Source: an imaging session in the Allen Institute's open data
# Some inhibitory cells in visual cortex surge when images begin, and others rise when they pause

When a trained mouse was shown a new set of pictures, about one in five inhibitory neurons near the surface of its primary visual cortex erupted. Their signal rose within seconds, stayed high for about two minutes, and then sank almost to its starting level although the pictures kept coming. Inhibitory cells deeper in the same patch of cortex did almost nothing comparable.

Scattered among these "surge cells", and below them, was a larger group with contrasting habits. These "ramp cells" were subdued during the surge and grew active whenever the pictures paused. Later the mouse gave up its task and began alternating sprints with rests, and the two groups separated again. Surge cells climbed through rests, while ramp cells were most active during sprints.

Alongside these slow swings, the inhibitory population kept a fast and accurate record of which picture was on the screen and whether it had just changed. It flagged nearly every change to one picture that the mouse never caught.

## The circuit and the experiment

Cortical inhibitory neurons divide their work. From other studies, parvalbumin cells restrain the cell bodies of excitatory neurons, and somatostatin cells restrain their dendrites. VIP cells mainly inhibit other inhibitory cells. Layer 1, at the surface, holds further types, including neurogliaform cells, which spread slow inhibition over the dendritic tips where long-range inputs arrive.

In this four-month-old female mouse, the calcium indicator jGCaMP8s was targeted to all inhibitory types. That allows their activity to be compared at the same moment, but it does not reveal which type any cell belongs to. The groups named here are defined by what they do, and they may be ends of a continuum.

The recording follows 427 cell bodies at eight depths from 30 to 285 µm, spanning roughly layers 1 to 3, about 11 times a second. Cells that appeared at two depths count once. Activity is given as the percentage rise of fluorescence above baseline (ΔF/F), and differences in it as points.

For an hour, one of eight natural images flashed for a quarter of a second every three quarters of a second. The mouse earned water by licking within three quarters of a second of a change of image, and it was free to run on a disc. The first five changes, all in the first minute, delivered water for free. On 202 occasions a flash was left out. By the protocol, this was the first session with these eight images.

The mouse worked for about 37 minutes, catching 83 of 147 changes and licking at 8% of ordinary repeats. It then caught none of the remaining 130. Nearly all the cells responded to the flashes (413, or about three quarters if all signal from the surrounding tissue is subtracted), beginning about 50 ms after onset. All measurements below come from this one session.

## 1. Shallow cells surge when the new images begin

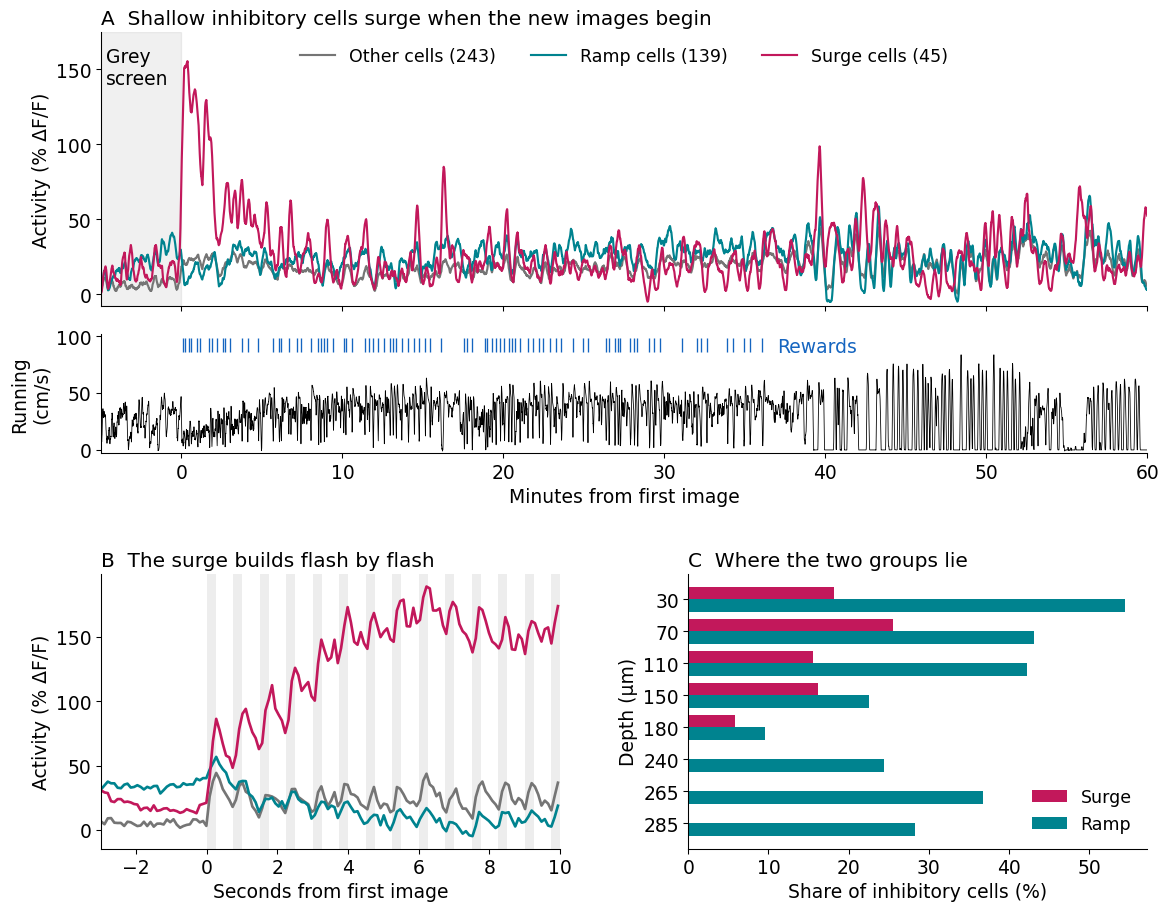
Forty-five cells were far more active in the first two minutes than in the middle of the session, by more than twice their usual fluctuation. They made up 42 of 228 cells at 30–150 µm, 3 of 52 at 180 µm, and none of 147 deeper down. As a group they rose from 16% on the preceding grey screen to 119% over the first two minutes. The calcium signal built up over six flashes, although the firing behind it probably jumped at the first. It then decayed with a time constant of about 2.5 minutes and settled at 21%. Cells outside the surge and ramp groups averaged only 23% in those first minutes, against 17% later.

The surge belonged to the cells themselves. Their raw brightness was 41% above its later level, while the surrounding tissue was up 5% and the other shallow cells were unchanged. It was well under way before the task's first lick or reward. The mouse ran slowly at first, but slow running later in the task left these cells at only 25%. Poorer signals at depth do not explain the layering either: by a criterion that ignores noise, only one deep cell qualified.

The cells had not exhausted themselves. They flared together to 92% at minute 16, around an unusually long stop with licking, and to 104% at minute 40, around the end of the mouse's first long rest. By then the images were no longer new, so novelty cannot be the only trigger.

A plausible mechanism is visual input amplified by an alerting signal, delivered by the feedback and neuromodulatory fibres that crowd the top of the cortex. About half the cells lay at 110 µm or deeper, probably below layer 1, so the group could include both layer 1 interneurons and shallow VIP cells. Both suggestions are guesses. The new images also arrived together with the start of the task and its free rewards, and this session cannot say how much of the surge an ordinary start would produce.

## 2. Responses wear down image by image, and partly recover

The surge cells' brief response to each flash also shrank. It was 17 points during the first ten showings of an image, 9 points for showings 20 to 40, and 6 points after the hundredth. Ramp cells declined more gently, from 8 to 5 points, and the remaining cells from 13 to 9.

Fading excitement would weaken all images together. But the images accumulated showings at different rates, so some were still fresh when others were well worn. Over the first 15 minutes, surge cells responded more to whichever images had been seen less. This held after allowing for elapsed time, image identity, running, licking and preceding activity (correlation with exposure −0.61, over 60 runs of an image). The relation also held in ramp cells (−0.49) and the rest (−0.38), where it was about a third as steep.

Not all of this was lasting familiarity. Images seen less had usually also been away longer, and the length of that absence predicted the surge cells' response at least as well (0.68). Allowing for it reduced the correlation with exposure to about −0.4. Recovery continued after the first 15 minutes. A change to an image seen within the last half minute then evoked 13 points across the population, against 17 for one absent more than two minutes. In surge cells the figures were 12 and 18.

The sustained surge also depended on the particular picture. Allowing for activity carried over from the previous image, it was higher for pictures seen less (−0.4) or longer ago (0.5).

An image's history thus registers within tens of showings and partly fades within minutes. The likely cause is a slowly recovering weakening of the excitatory inputs that carry each image, either at their synapses or earlier in the pathway.

## 3. A third of the cells rise when the images pause

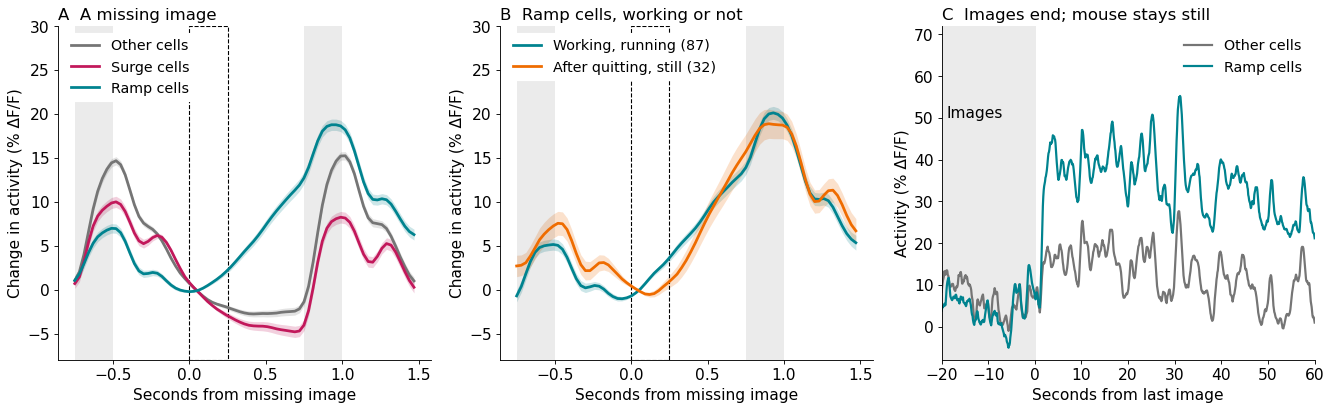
When a flash was omitted, 142 cells increased their activity through the gap, by 9 points on average. The climb began around the time the flash was due and continued until the next one arrived. It was dependable: of the cells identified from half the omissions, 99% also rose in the other half.

These were almost entirely different cells from those that surged. In the upper 150 µm, only 3 of 42 surge cells ramped, compared with 90 of their 186 neighbours. Those three are counted as surge cells here, leaving 139 ramp cells. Ramping was common at 30–110 µm (48% of cells), scarce at 150–180 µm (17%), and more common again at 240–285 µm (30%).

Omission ramps are a known feature of VIP cells in this task. However, Garrett and colleagues (eLife, 2020) found them with familiar images and saw little omission activity with novel ones. Here, on the first day with these images, the ramp was near full size within ten minutes and showed no steady growth during the working period. The ramp cells may include types other than VIP, or this more sensitive indicator may reveal weaker ramps.

The ramp did not depend on the mouse working for water. It measured 10.5 points while the mouse worked and ran, and 11.7 points when it had quit and sat still. It was smaller, 4.5 points, in the three seconds after a reward.

The end of the task hints at its cause. When the flashes stopped for good, with the mouse motionless throughout, ramp cells jumped from 5% and averaged 35% over the next minute. The remaining non-surge cells went only from 7% to 12%. Cells with steeper omission ramps tended to rise further (rank correlation 0.48).

The start of the task gives weaker evidence. Ramp cells fell from 35% to 7% within ten seconds, but the mouse also slowed then, and the dip did not last. They averaged 26% in the middle of the task, above their 21% over the five minutes of opening grey.

A signal that merely marked one missing flash should not last a minute. One possibility is that the image stream holds these cells down, perhaps through visually driven somatostatin cells, and an omission exposes the first moments of their release. The ending happened only once and could itself have aroused the mouse, so a contribution from expectation remains possible.

## 4. Surge cells build during rests, and ramp cells favour sprints

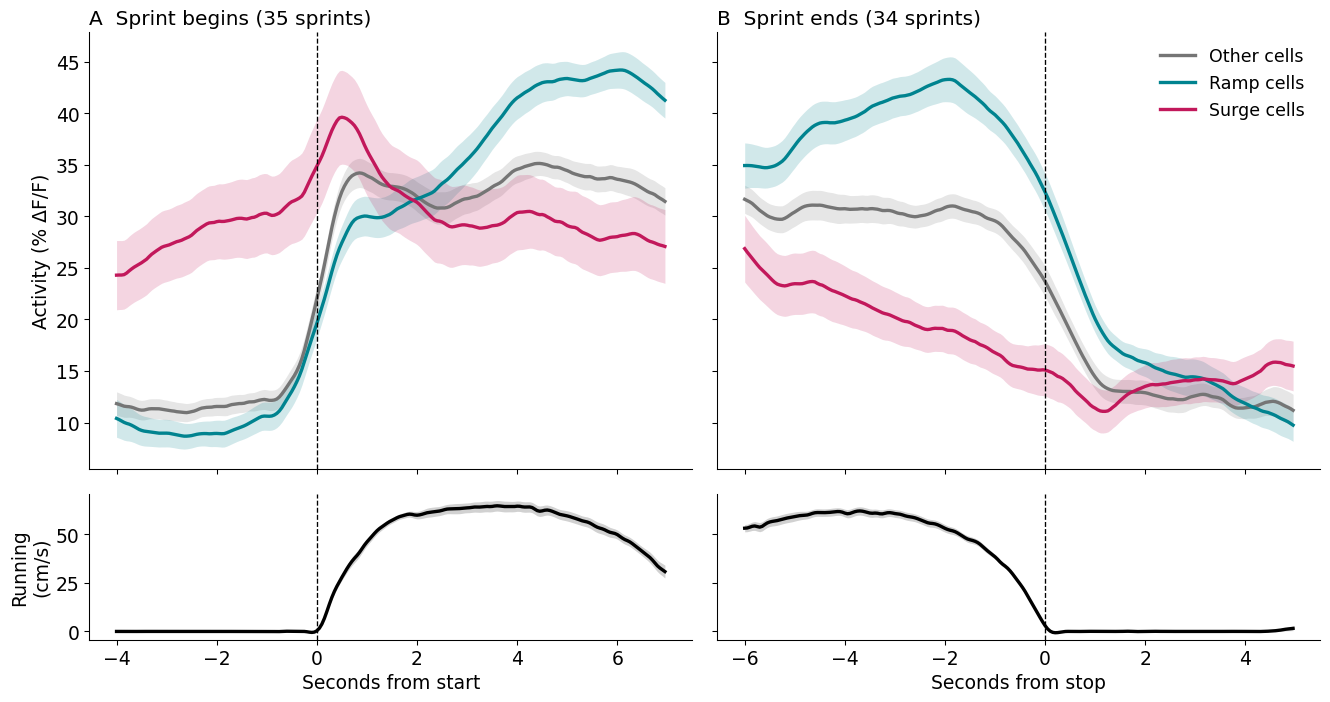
While it worked, the mouse ran almost continuously and was still only 3% of the time. After quitting it was still half the time, and in between it made 60 running bouts. A typical one lasted 8 seconds and reached 66 cm/s, and a new one began about every 17 seconds.

Running raised the activity of 355 cells and lowered that of 21. Ramp cells went from 9% at rest to 40% in motion, and the remaining non-surge cells from 11% to 32%. Surge cells looked indifferent on average, at 30% during rest and 28% during running.

That average hides a cycle. From early to late in a rest, surge cells gained 14 points while ramp cells lost 5 (41 rests). From early to late in a sprint, at moments when the speed was the same, surge cells lost 7 points while ramp cells gained 12 (57 sprints). The remaining cells changed by less than one point in either comparison and simply stepped up and down with locomotion. The surge cells' signal thus peaked just after a sprint began, and the ramp cells' about six seconds in.

Calcium signals take a second or so to follow firing, and that lag could produce both declines and some or all of the ramp cells' late rise. It cannot explain the surge cells' climb during rests, which is the firmest part of the cycle.

Ramp cells began rising before the disc moved, gaining 5 points in the last three quarters of a second of rest, and the remaining non-surge cells gained nearly as much. This suggests a widespread central signal that accompanies the decision to run, although postural movements could precede the disc too.

Bugeon and colleagues (Nature, 2022) showed that closely related inhibitory subtypes, including putative neurogliaform subtypes, can prefer opposite behavioural states. This session adds that some cells depend on how long a state has lasted. One guess is that the two groups inhibit each other. Against a simple seesaw, their fluctuations during the task were weakly positively correlated (0.12 between groups, compared with 0.38 among surge cells). Different sensitivities to a slow arousal signal would explain the cycle equally well.

## 5. The previous flash sets the size of the next response

While the mouse worked, a changed image evoked 14 points across the population, against 8 points for the same image when repeated. The change response was the larger in 95% of cells. It outlived the mouse's interest: after quitting, changes evoked 13 points, the very next flash evoked 6, and later repeats stayed near 6. A single showing produced essentially all of this short-term adaptation.

A pause partly undid it. Over the whole session, an unchanged image that followed an omission evoked 11 points, between an ordinary repeat (7) and a true change (14). Some of that gain may reflect the calcium signal starting from a lower level. Still, the population pattern resembled a change on about half to two thirds of such flashes while the mouse worked, and the mouse was fooled as well. It licked at 25% of them, three times its usual rate, though the cells did not predict which ones.

Hu and colleagues (PLoS Computational Biology, 2021) showed that a network with depressing synapses solves this task and makes the same error after omissions. The inhibitory cells here probably inherit such depression from their excitatory inputs. On this view, pathways used by the last image are briefly weakened, and either a different image or a longer wait restores the response.

## 6. The cells register changes that the mouse misses

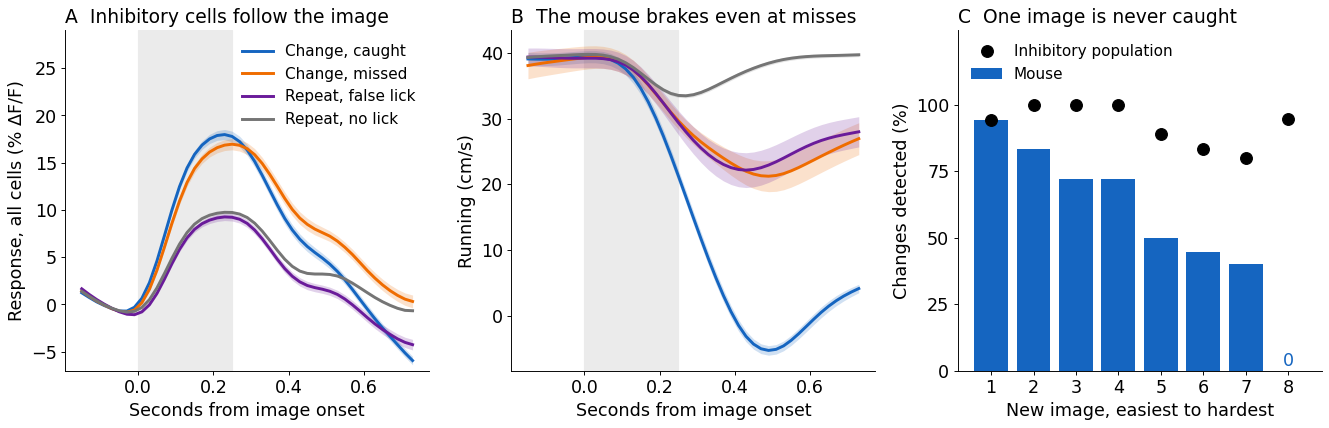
The first fifth of a second of population activity was enough to tell a change from a repeat. A readout tested on trials it had not learned from, and set to mistake 5% of repeats, detected 78 of the 83 changes the mouse caught. It also detected 58 of the 64 changes the mouse missed while working, and 87 of 118 in the last 21 minutes, when the mouse had quit. For a given image, this signal separated hits from misses no better than chance (0.52, where 0.5 is chance and 1 is perfect).

One image made the gap stark. The mouse caught 40–94% of changes to the other seven, but none of 19 changes to this one. The inhibitory population flagged 18 of them (15 to 19, depending on the readout).

False licks showed the converse. The response before a mistaken lick at an ordinary repeat was the same size as before no lick, 8 points in both cases, and it looked like a change no more often than other repeats did. Activity before the flash gave no consistent warning.

The clearest early sign of the decision was in the legs. The working mouse braked by about 6 cm/s at each ordinary flash. Before a hit, the braking deepened within about 0.2 seconds and became a full stop, ahead of the lick at 0.58 seconds. Missed changes did not all go unnoticed. The mouse braked by 17 cm/s at them, and by 14 cm/s even for the image it never caught. After 15 of the 64 misses it licked, but too late.

The braking habit vanished when the mouse quit. Yet at matched running speed, the cells' flash response was the same before and after quitting (7.4 and 7.7 points), so it was not a product of braking. Their background level was higher after quitting, but the surrounding tissue brightened too, and slow drift could contribute.

Most misses therefore did not arise because this patch of cortex failed to register the change. The probable bottleneck lies in how later circuits weigh the evidence and commit to a lick. Those circuits may rely on excitatory cells or on parts of the visual field that were not recorded here.

## 7. Image preferences are broad and mostly stable

Most cells (391 of 427) distinguished among the images, but broadly. A typical responsive cell gave more than half its best response to six of the eight. This fits the established view that many inhibitory cells pool input from excitatory neighbours with varied preferences.

A cell's profile across images in the first 18 minutes matched its profile in the last 21 with a median correlation of 0.73. Unrelated cells matched at about 0.2, and interleaved trials from the working period at 0.87. The single favourite image was more fragile. It stayed the same in 41% of cells, against 17% by chance and 55% for interleaved trials. Some real change is likely, though shifts in behaviour and up to about 10 µm of focal drift could account for part of it.

Together the cells held a durable code. Patterns from the first 18 minutes identified the image on 88% of single flashes later in the working period, where chance is 12.5%. After the mouse quit, they still identified 82% during running, but only 57% during rest. Stopping running cost the code far more than stopping work did, probably because flash responses at rest were only about half as large.

## What this suggests about the circuit

In this mouse, inhibition carried a fast description of the screen, shaped by the last flash and the last few minutes, and largely independent of the choice to lick. It also carried a slow change in which cells were most active. Surge cells dominated the first encounter with the images and built up during rests. Ramp cells came to the fore during pauses in the images and during sprints.

If the two groups contact different targets, these shifts would redirect inhibition within the upper cortex over seconds to minutes. That remains a hypothesis until the cells' molecular types and connections are known.

